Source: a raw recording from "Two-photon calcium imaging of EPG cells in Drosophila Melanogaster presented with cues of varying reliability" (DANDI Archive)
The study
The authors image EPG (head-direction, or compass) neurons in head-fixed Drosophila walking on an air-supported ball, with a visual stripe and/or wind as direction cues, to ask how cue reliability shapes the head-direction signal and how cues are combined and learned.

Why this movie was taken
One of many recordings across flies and cue blocks; nobody chose it for what it shows. Adult female, fly 31 (60D05/GCaMP7f), final block: wind alone, in closed loop (moving with the fly's own turns), after paired stripe and wind. The protocerebral bridge runs across the frame; each half maps the full circle of directions. Top: GCaMP7f fluorescence (brighter with calcium). Bottom: rise above each pixel's 20th percentile in this clip; leftover brain movement can also show. Mean of 12 planes, 3 volumes averaged per frame (about 0.33 s), motion-corrected in-plane, smoothed, fixed contrast, possibly mirrored; 59.47 s, 183 frames, scale not recorded. Depth is lost. The stretch had the most turning of three random ones. Logged cumulative heading (every 1.5 s): 0° at 0 s, 129° at 1.5 s, -381° at 19.5 s, -240° at 42 s, -725° at 55.5 s, -618° at 58.5 s, with reversals between.

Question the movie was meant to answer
How is EPG activity distributed along the bridge over time, and does it relate to the fly's turning when wind is the only cue?

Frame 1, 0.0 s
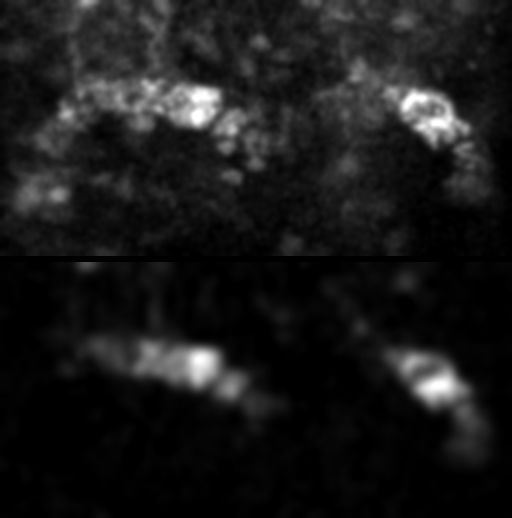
EPG neurons form the fly's compass. From other work, each has dendrites in one wedge of the ring-shaped ellipsoid body and sends its axon to one glomerulus of the protocerebral bridge. Local excitation and broad inhibition allow one group of neighbouring directions to win, forming a "bump". PEN neurons, which carry turning signals, push it around the ring, and ring neurons carrying visual and wind information anchor it to the world. Because both bridge halves map the full circle, one bump in the ring should appear as two in the bridge, moving in the same direction along it. Here the stripe is gone, so the experiment tests whether wind and self-motion alone keep the bump tied to heading.

The compass already holds a coherent state: GCaMP7f reports high calcium at one site in each half, toward the midline in one and toward the lateral end in the other, about half a bridge apart, as two copies of a single heading estimate should be. Weaker activity extends laterally from the first peak, perhaps neighbouring directions or calcium left from a recent movement of the bump. The bump's position has an arbitrary offset from true heading, so a single frame cannot show whether it is accurate; its movement during turns can.

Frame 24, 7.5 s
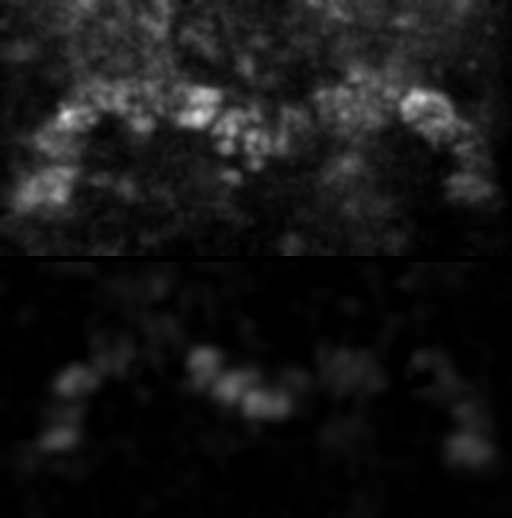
The bump swings one way around the compass and back past its start, as expected if turning signals drive it. By 1.3 s, the EPG peak in the first half has moved about two glomeruli laterally while activity in the other spreads toward the midline: the same direction along the bridge in both. The shift is greatest near 2.0–2.3 s, at about 75°, smaller and later than the logged 129° turn at 1.5 s; circuit lag, averaging and slow GCaMP7f could all contribute. Activity returns by 3.9 s, then continues the opposite way, toward the midline in the first half and the lateral end in the second. Heading did reverse, falling to 18° at 3.0 s and −42° at 7.5 s, though its small rise to 55° at 4.5 s leaves no clear mark on the bump.

At 7.5 s activity is spread over the first half's medial and lateral glomeruli and the second's lateral end. Since the map is circular, the bump is probably wrapping past its edge. GCaMP7f looks much weaker, but the fly is turning at about 50° per second, not resting, and the glomeruli now active beside the midline and at the second half's lateral end are inherently dimmer here, so only part of the loss need be a weaker bump.

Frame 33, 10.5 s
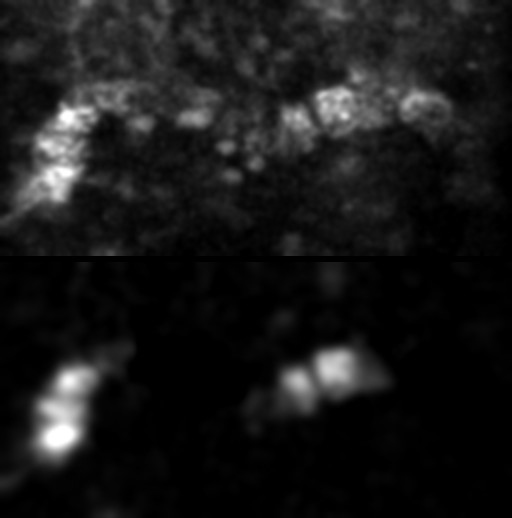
The compass has completed its wrap, and the bump has re-formed as one strong, compact state. Between 7.5 and 8.5 s, EPG calcium fades from the first half's medial glomeruli and the second half's lateral end, while it rises in the first half's lateral glomeruli and the second half's medial ones. On a circular map these are neighbouring directions, so this supports the wrapping suggested at 7.5 s. It also follows the fly: heading fell 81° between 7.5 and 9.0 s and kept falling, and the bump travelled about 105° the matching way by 9.5 s.

By 9.1–9.5 s both copies reach about one glomerulus further, then pull back slightly by 9.8 s and stop. Heading kept falling, to −181° at 10.5 s, so no logged reversal explains the retreat; the bump has stopped while the fly turns on.

The bump sharpens as it stops travelling, its active glomeruli brightening through 9.8 s. Less blur and slow GCaMP7f build-up may contribute, but the winning neurons probably fire more strongly too, with local excitation sustaining them and inhibition quieting the rest. Without the stripe, the circuit still holds a single heading estimate; whether wind anchors it remains open.

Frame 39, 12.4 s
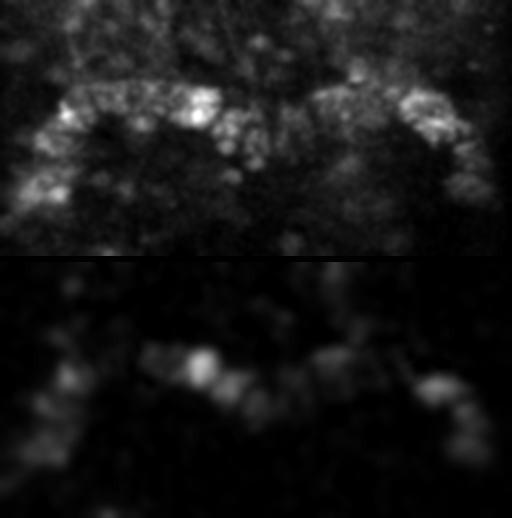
The compass falls behind the fly, then changes heading suddenly. Through 11.8 s the bump is nearly stationary: within the first half's lateral group, the EPG peak shifts one or two glomeruli medially, while the second half's shifts slightly laterally. Yet heading fell 109° between 10.5 and 12.0 s, far more than the bump moved, so self-motion is not updating the compass faithfully here.

At 12.1 s both copies dim as calcium rises on either side of the midline and at the second half's lateral end, with the first half's middle glomeruli dark. By 12.4 s the peaks lie in the first half's medial and the second half's lateral glomeruli, about a third of the circle away. The order fits travel past the map's edge, undoing the 7.5–8.5 s wrap.

That direction accompanied rising heading in the opening turn, but heading here was falling, then flat (−290° at 12.0 s, −289° at 13.5 s). PEN drive from the logged turn is therefore a poor explanation. The change may be a late correction of the accumulated error, perhaps by wind acting through ring neurons, or a jump; neither input is measured.

The low, split signal probably combines averaging with GCaMP7f decaying at the old site and rising at the new one, so two groups need not mean two competing headings.

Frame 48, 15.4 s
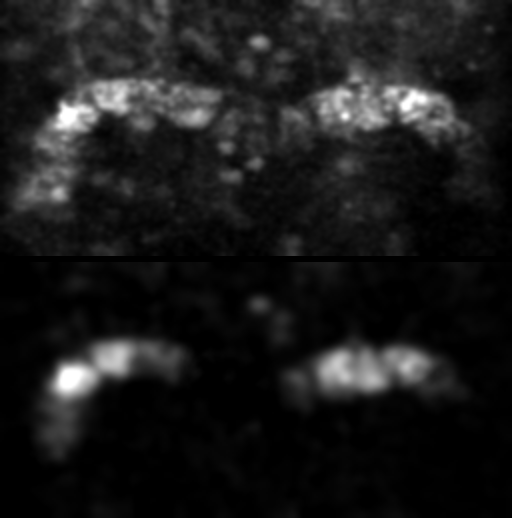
The compass settles on one heading for about a second, then follows a turn. By 13.1–13.7 s, EPG calcium strengthens in the first half's medial and middle glomeruli and the second half's lateral ones, while the old lateral signal in the first half fades. That supports reading the split at 12.4 s as a transition rather than two lasting headings. The fly did not turn over this stretch (logged change 1° from 12.0 to 13.5 s), so the bump finished its shift without matching self-motion.

At 14.4 s activity broadens, and by 15.0 s the bump has moved laterally in the first half and toward the midline in the second, roughly a quarter of the circle. The intervening glomeruli take over in order while those beside the midline stay dark, good evidence for travel through the middle. Heading rose 66° between 13.5 and 15.0 s, so direction agrees with the turn and PEN drive is a likely cause, though the bump moved somewhat further than the fly.

By 15.4 s the bump has nearly stopped, GCaMP7f is little changed and the trailing flank dims, probably as recurrent excitation and inhibition restabilise it. One matched turn cannot separate wind anchoring from self-motion.

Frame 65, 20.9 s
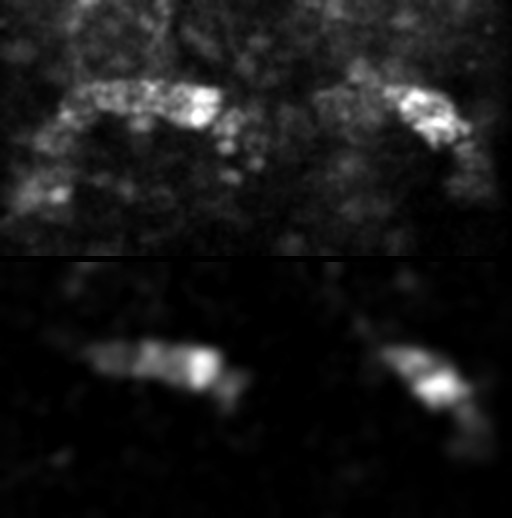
The compass swings with a large turn, then stays broad for about a second before re-forming. The bump holds through 16.3 s and creeps laterally by 17.0 s. From 17.3 s EPG calcium shifts back through the first half's middle glomeruli, and by 17.6–18.3 s it lies there and further medially, with the second half's activity more lateral. The middle stays lit and the glomeruli beside the midline stay dark, so the route is through the middle, not past the map's edge. Heading fell 95° between 16.5 and 18.0 s, the matching direction.

At 19.0–19.9 s activity is spread over many glomeruli in both halves, almost evenly at 19.3 s. Total GCaMP7f over the bridge is unchanged, so the bump has spread rather than simply faded. The fly was reversing: heading fell to −381° at 19.5 s and rose to −309° at 21.0 s. A quick reversal blurred by averaging and slow indicator decay could contribute, as could weaker confidence in heading; a pause in turning fits poorly. By 20.9 s one group wins again, probably as excitation and inhibition sharpen it.

Heading near then is 51° from the start modulo a full turn, and the bump is within about a glomerulus of its starting sites, hinting at a preserved offset.

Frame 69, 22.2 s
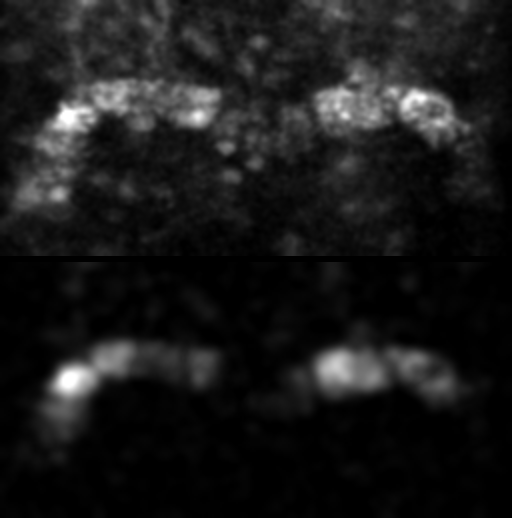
The compass holds its heading briefly, then swings roughly a third of the circle in about 0.6 s. The EPG bump is steady to 21.2 s. At 21.6 s the old peaks still lead, but calcium rises at the first half's lateral shoulder and in the second half's medial group. By 21.9 s activity runs almost evenly from the shoulder through the middle glomeruli, and by 22.2 s the first half's lateral shoulder and the second half's medial group win.

The glomeruli just medial to the shoulder brighten before it leads, while the first half's far lateral end and the glomeruli beside the midline stay dim. That order favours travel through the middle over the map's edge. The direction is that of the opening positive turn, and logged heading rose 72° from 19.5 to 21.0 s and another 34° by 22.5 s. PEN drive probably pushed the bump, with inhibition silencing the old group and slow GCaMP7f decay leaving its trace.

The bump moved about 120°, much more than that 34°. A fast turn and return between logged points could be hidden, or the compass overshot the fly.

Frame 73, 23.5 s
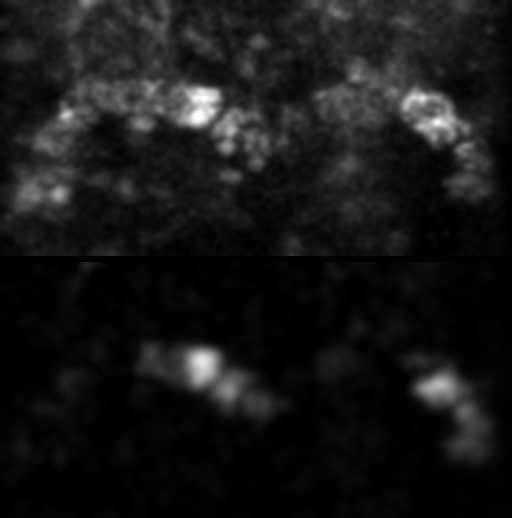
The compass reverses at once and goes back the way it came, then settles. At 22.5 s EPG calcium fades from the first half's lateral shoulder and the second half's medial group as it rises through the first half's middle and medial glomeruli and the second half's lateral ones; by 22.9 s these have won. The first half's middle glomeruli stay active while its far lateral arm and the glomeruli beside the midline are dim, so the bump retraces its path rather than completing a lap.

Logged heading turned at about the same time, rising to −275° at 22.5 s and falling to −328° by 24.0 s. The direction matches, so PEN drive of the opposite sign is likely, but the bump's return of about 160° is again larger than the 53° logged.

From 22.9 to 23.5 s the bump creeps slightly onward: the old sites fade and the flank ahead strengthens in both halves, probably as recurrent excitation and inhibition restabilise it. Heading has also come back close to its 21.0 s value, so the bump's return near its 21.2 s sites is what a preserved offset predicts, whether wind or self-motion maintains it.

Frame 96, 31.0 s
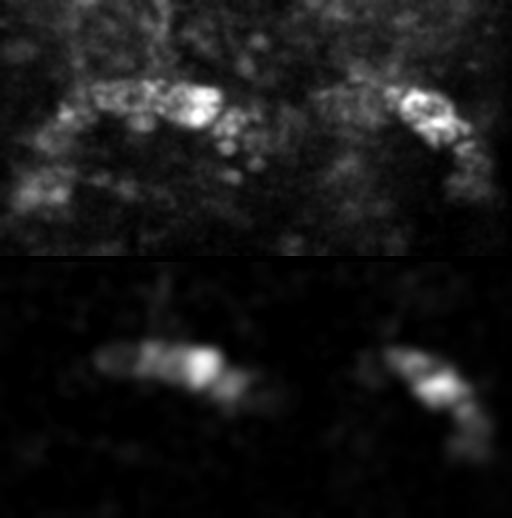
The compass swings repeatedly to either side of one heading as the fly turns back and forth. From 23.5 to 25.5 s the EPG bump travels about a quarter of the circle toward the midline in the first half and the lateral end in the second, until the first half's far lateral end dominates and the bump straddles the map's edge. By 27.1 s it has returned, stronger. By 28.4 s it has gone as far the other way, filling the first half's middle glomeruli; it drops back within about half a second, dips weakly toward the midline at 30.4 s and is back by 31.0 s.

Neighbouring glomeruli are recruited each time, favouring graded movement by PEN drive over jumps. Each excursion has a matching turn: heading fell to −377° at 25.5 s, rose to −278° at 28.5 s and fell to −341° at 30.0 s. The bump's excursions are roughly one and a half to two times larger than these logged changes, so direction is followed better than size.

The fly itself kept returning to similar headings (−328°, −305° and −341° at 24, 27 and 30 s). The bump's repeated return to one site therefore needs no preferred position in the ring, though it does not exclude one.

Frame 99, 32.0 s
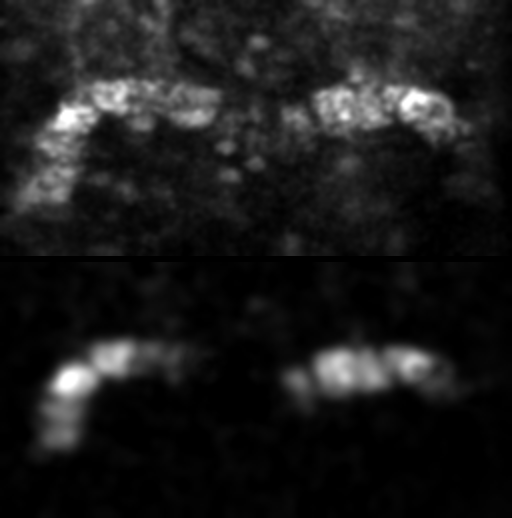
The compass leaves the heading it had hovered around since 23.5 s and swings about a third of the circle, mostly in about 0.6 s. At 31.4 s the EPG peaks have barely moved, but the first half's middle glomeruli strengthen while the flank beside the midline weakens, as does the second half's lateral end. By 31.7 s calcium spans most of both halves. By 32.0 s the first half's lateral shoulder wins and its medial site has nearly faded, while the second half's activity has spread to its medial group.

The flank ahead rises before the peaks shift, favouring a bump pushed through the middle by PEN drive over a jump or return across the map's edge. The broad profile at 31.7 s is probably averaging plus slow GCaMP7f decay; the second half's lingering lateral signal fits this too.

The direction matches the fly's turn: heading rose 93° between 30.0 and 31.5 s. The bump moves about 135° from 31.0 to 32.0 s, somewhat later and further than the fly, so the match is good in sign but loose in size. It does not separate wind anchoring from self-motion.

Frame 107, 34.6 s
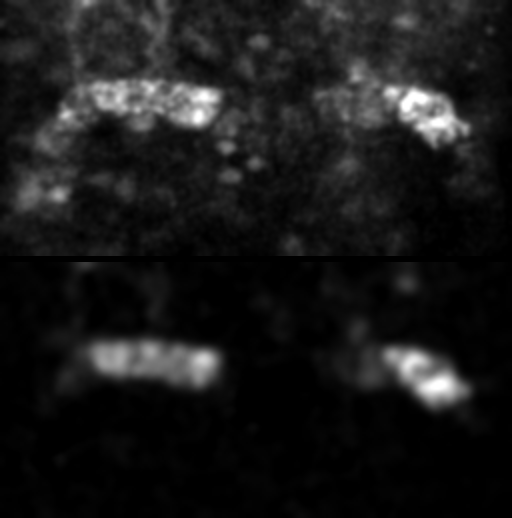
The compass turns back before completing a lap and returns toward the heading it hovered around from 23.5 to 31 s. The EPG bump first wavers: it retreats slightly at 32.3 s, then advances again by 33.0 s, when the first half's lateral shoulder and the second half's medial group dominate. From 33.3 s calcium shifts through the first half's middle glomeruli toward the midline, and toward the lateral end in the second. Most of this happens by 33.7 s; over the next second the bump creeps onward while its trailing flank fades.

Adjacent glomeruli take over in order in both halves, good evidence for graded travel, probably under PEN drive of the opposite sign. Heading agrees: it fell 64° between 33.0 and 34.5 s as the bump moved back about 85°. The second half's lateral signal had not faded at 32.3 s, so slow GCaMP7f decay alone, my suggestion at 32.0 s, explains it poorly; a broad or briefly retreating bump fits better.

The fly's heading is also back near its 30.0 s value, so this return follows the animal and does not require a preferred ring position. It still does not show that wind anchors the bump.

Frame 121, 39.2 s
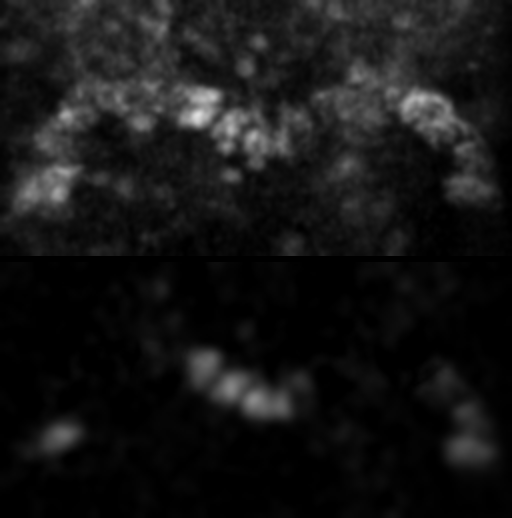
The compass drifts back and forth for about three seconds, then moves faster and begins to wrap around its map's edge. From 34.6 to 36.3 s the EPG bump moves about 50° toward the midline in the first half and the lateral end in the second, then returns about 30° by 37.3 s. By 38.6 s the trailing flank has mostly faded; by 39.2 s activity runs through the glomeruli beside the midline, and the first half's far lateral end has lit up, as it should if the bump straddles the edge.

Ordered recruitment favours graded movement over a jump, but only the last part clearly follows turning. Heading rose 43° between 34.5 and 36.0 s while the bump moved the way that usually goes with falling heading; a correction of an earlier overshoot could explain this. From 37.5 to 39.0 s heading fell 60° and the bump moved the matching way, by about 100° from 37.3 to 39.2 s.

GCaMP7f looks weaker at 39.2 s mainly because the bump has reached inherently dimmer glomeruli: those beside the midline are then near the top of their own range. A truly weaker bump is not needed.

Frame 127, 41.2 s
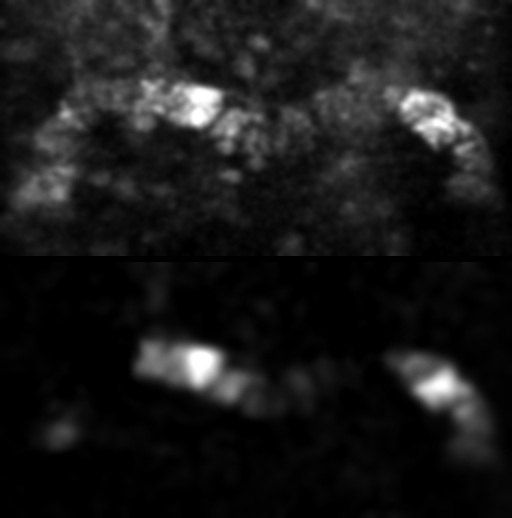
The compass abandons its wrap and turns back to the sites it has hovered around since 23.5 s. At 39.5 s the EPG bump still straddles the map's edge. From 39.9 s calcium fades at the first half's far lateral end and beside the midline while the medial peak brightens; in the second half, activity climbs from the lateral end toward the midline. By 40.5 s the first half's middle glomeruli join, and this leading flank grows through 41.2 s. Allowing for differing brightness between glomeruli, the bump has moved about 60°.

Ordered exchange in both halves favours graded travel under reversed PEN drive, and the fly did reverse: heading rose from −357° at 39.0 s to −316° at 40.5 s and was still rising. Direction agrees, and the size is close to what the fly had turned.

GCaMP7f rises in raw fluorescence too, but much of that comes from the bump moving onto inherently brighter glomeruli, with indicator build-up adding to it, so it need not mean that the EPG neurons fire more.

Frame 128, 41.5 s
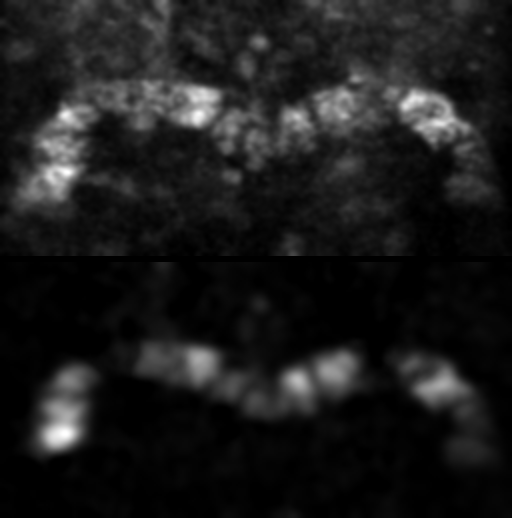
The compass makes another fast swing, caught mid-change: within about a third of a second, EPG calcium rises in the first half's lateral glomeruli, strongest near the far end, and in the second half's two groups near the midline, while the old peaks dim. Both new sites lie roughly a third to half of the circle away, as two copies of one shifted bump should.

The first half's middle flank, which was growing at 41.2 s, now fades, and the gap between it and the lateral arm stays dark. Meanwhile the far lateral end leads and glomeruli beside the midline are active. That favours travel across the map's edge, though a jump remains possible. Averaging and slow GCaMP7f decay can explain the coexisting old and new sites.

This route runs against the fly. Heading rose 76° between 40.5 and 42.0 s, whereas crossing the edge this way has gone with falling heading, as at 7.5–8.5 s. PEN drive from the logged turn is therefore a poor explanation, unless a fast opposite turn was missed. With a preserved offset, this heading should bring the bump to the glomerulus just medial to the lateral shoulder, lit near 1.5–2.3 s; that is the one left dark.

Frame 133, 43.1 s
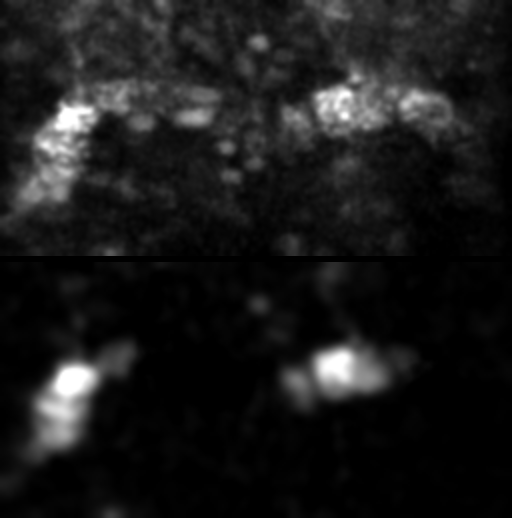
The compass finishes its fast swing, settles briefly as one strong estimate, then creeps onward. By 42.2 s EPG calcium has gone from the first half's medial glomeruli and nearly so from the second half's lateral end, while the first half's lateral arm and the second half's medial groups brighten. The coexisting sites at 41.5 s were therefore a handover, with inhibition probably silencing the old group.

From 42.5 to 43.1 s the peak passes from the first half's far lateral end to its shoulder and recruits the next glomerulus; in the second half, the flank nearest the midline fades as activity spreads laterally. This continues the direction inferred across the map's edge, supporting that route over a jump. The creep fits the slight logged fall, 36° from 42.0 to 43.5 s.

The estimate itself is wrong by the compass's earlier standard. Heading at 42.0 s is within about 10° of that at 1.5 s, modulo full turns, yet the bump is now in the outermost three glomeruli of the first half, not the one just medial to the shoulder, an error of about 130°. The offset has broken, at least for now: a sharp, strong bump need not be an accurate one.

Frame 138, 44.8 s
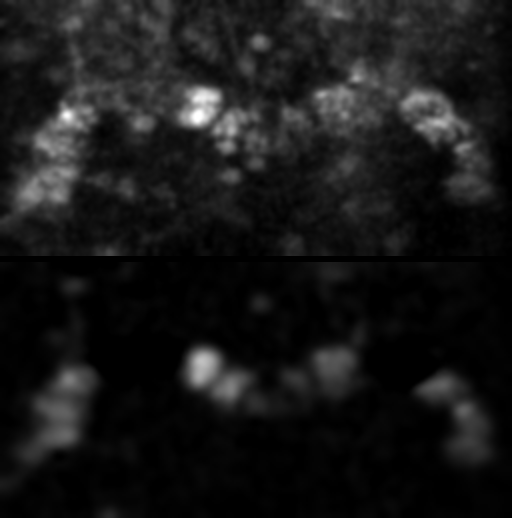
The compass loses its strong lateral estimate and begins handing over to directions about a third of the circle away. The EPG bump holds through 43.5 s. At 43.8 s calcium rises faintly in the first half's medial glomeruli, beside the midline and in the second half's lateral arm; by 44.1 s the old peaks have collapsed. The first half's medial site and the second half's lateral arm then strengthen, but by 44.8 s the old sites are dimmer yet still active.

The first half's middle glomeruli go dark while its far lateral end persists and even brightens slightly at 44.4 s. Activity therefore forms one broad arc across the map's edge, which slow GCaMP7f decay alone explains poorly. Allowing for their lower brightness, the glomeruli beside the midline rise as early as the medial site, so the bump probably crossed the edge rather than jumped.

That crossing should go with rising heading, but heading fell 50° between 43.5 and 45.0 s. Turning signals alone would have pushed the bump the other way, so this looks like another update not driven by the logged turn. A sensory cue such as wind could be pulling the misplaced bump, or the network is unstable; the movie cannot say which. Inhibition has not yet restored one compact bump.

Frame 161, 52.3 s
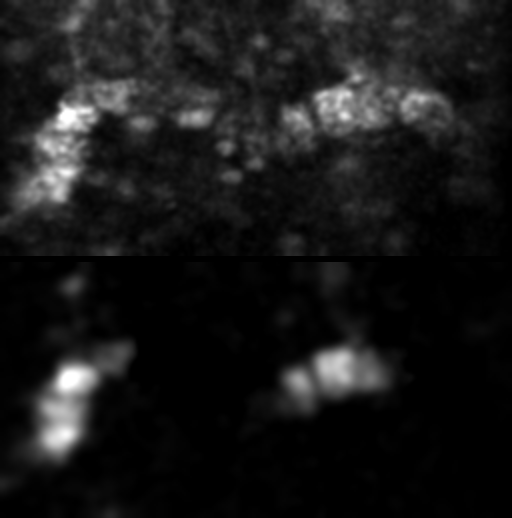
The compass completes its handover, follows a turn past the map's edge, then lags the fly. By 46.1 s EPG calcium has nearly gone from the first half's lateral arm, so the two sites at 44.8 s were not lasting rival estimates. Heading at 46.5 s is near its 39.0 and 0 s values modulo full turns, and the bump is within about a glomerulus of its starting sites: the error of 42 s has been removed, although the fly did not turn in the direction the bump took.

From 46.4 s calcium moves in order to the glomeruli beside the midline, and by 48.4 s to the first half's lateral arm, as heading fell steadily at about 25–35° per second. The low, widespread GCaMP7f at 47.4 s comes as the bump crosses dim edge glomeruli and shifts quickly, so a lapse in confidence is not needed. This is a graded edge crossing, probably under PEN drive.

The bump then creeps the same way, recruiting the glomerulus medial to the shoulder by 51.0–51.3 s, and retreats by 51.6–52.3 s. From 48.4 to 52.3 s it moved only about 30° net while the fly turned about 140°. It stalled in this same region at about 10–12 s, hinting at a sticky position in the ring.

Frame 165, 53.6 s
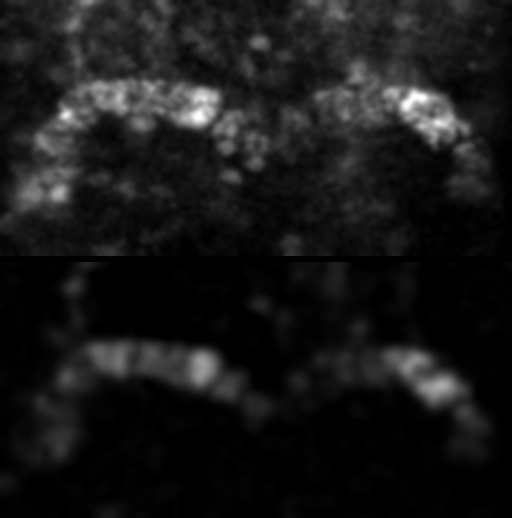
The compass leaves the heading it had held since 48.4 s and sweeps through the middle of its map in steps. The EPG bump is still at 52.6 s. By 52.9 s calcium fades from the first half's lateral arm as the glomerulus medial to the shoulder brightens, and the second half's activity shifts the same way, away from the midline. Little travels by 53.3 s while the trailing sites dim; by 53.6 s the lead reaches the first half's medial glomeruli and the second half's lateral arm, roughly a third to half of the circle from the start.

Neighbours take over in order in both halves, with the middle lit throughout, good evidence for graded PEN drive over a jump. The low, broad profile at 53.6 s probably reflects fast movement within the frame plus slow GCaMP7f decay and rise, though a weaker bump is possible.

The direction matches the fly's turn: heading fell 122° between 52.5 and 54.0 s, about 80° per second. The bump moved further, about 155° from 52.6 to 53.6 s, making up the turning it had missed while stalled. Wind may have helped it catch up, but that is not shown.

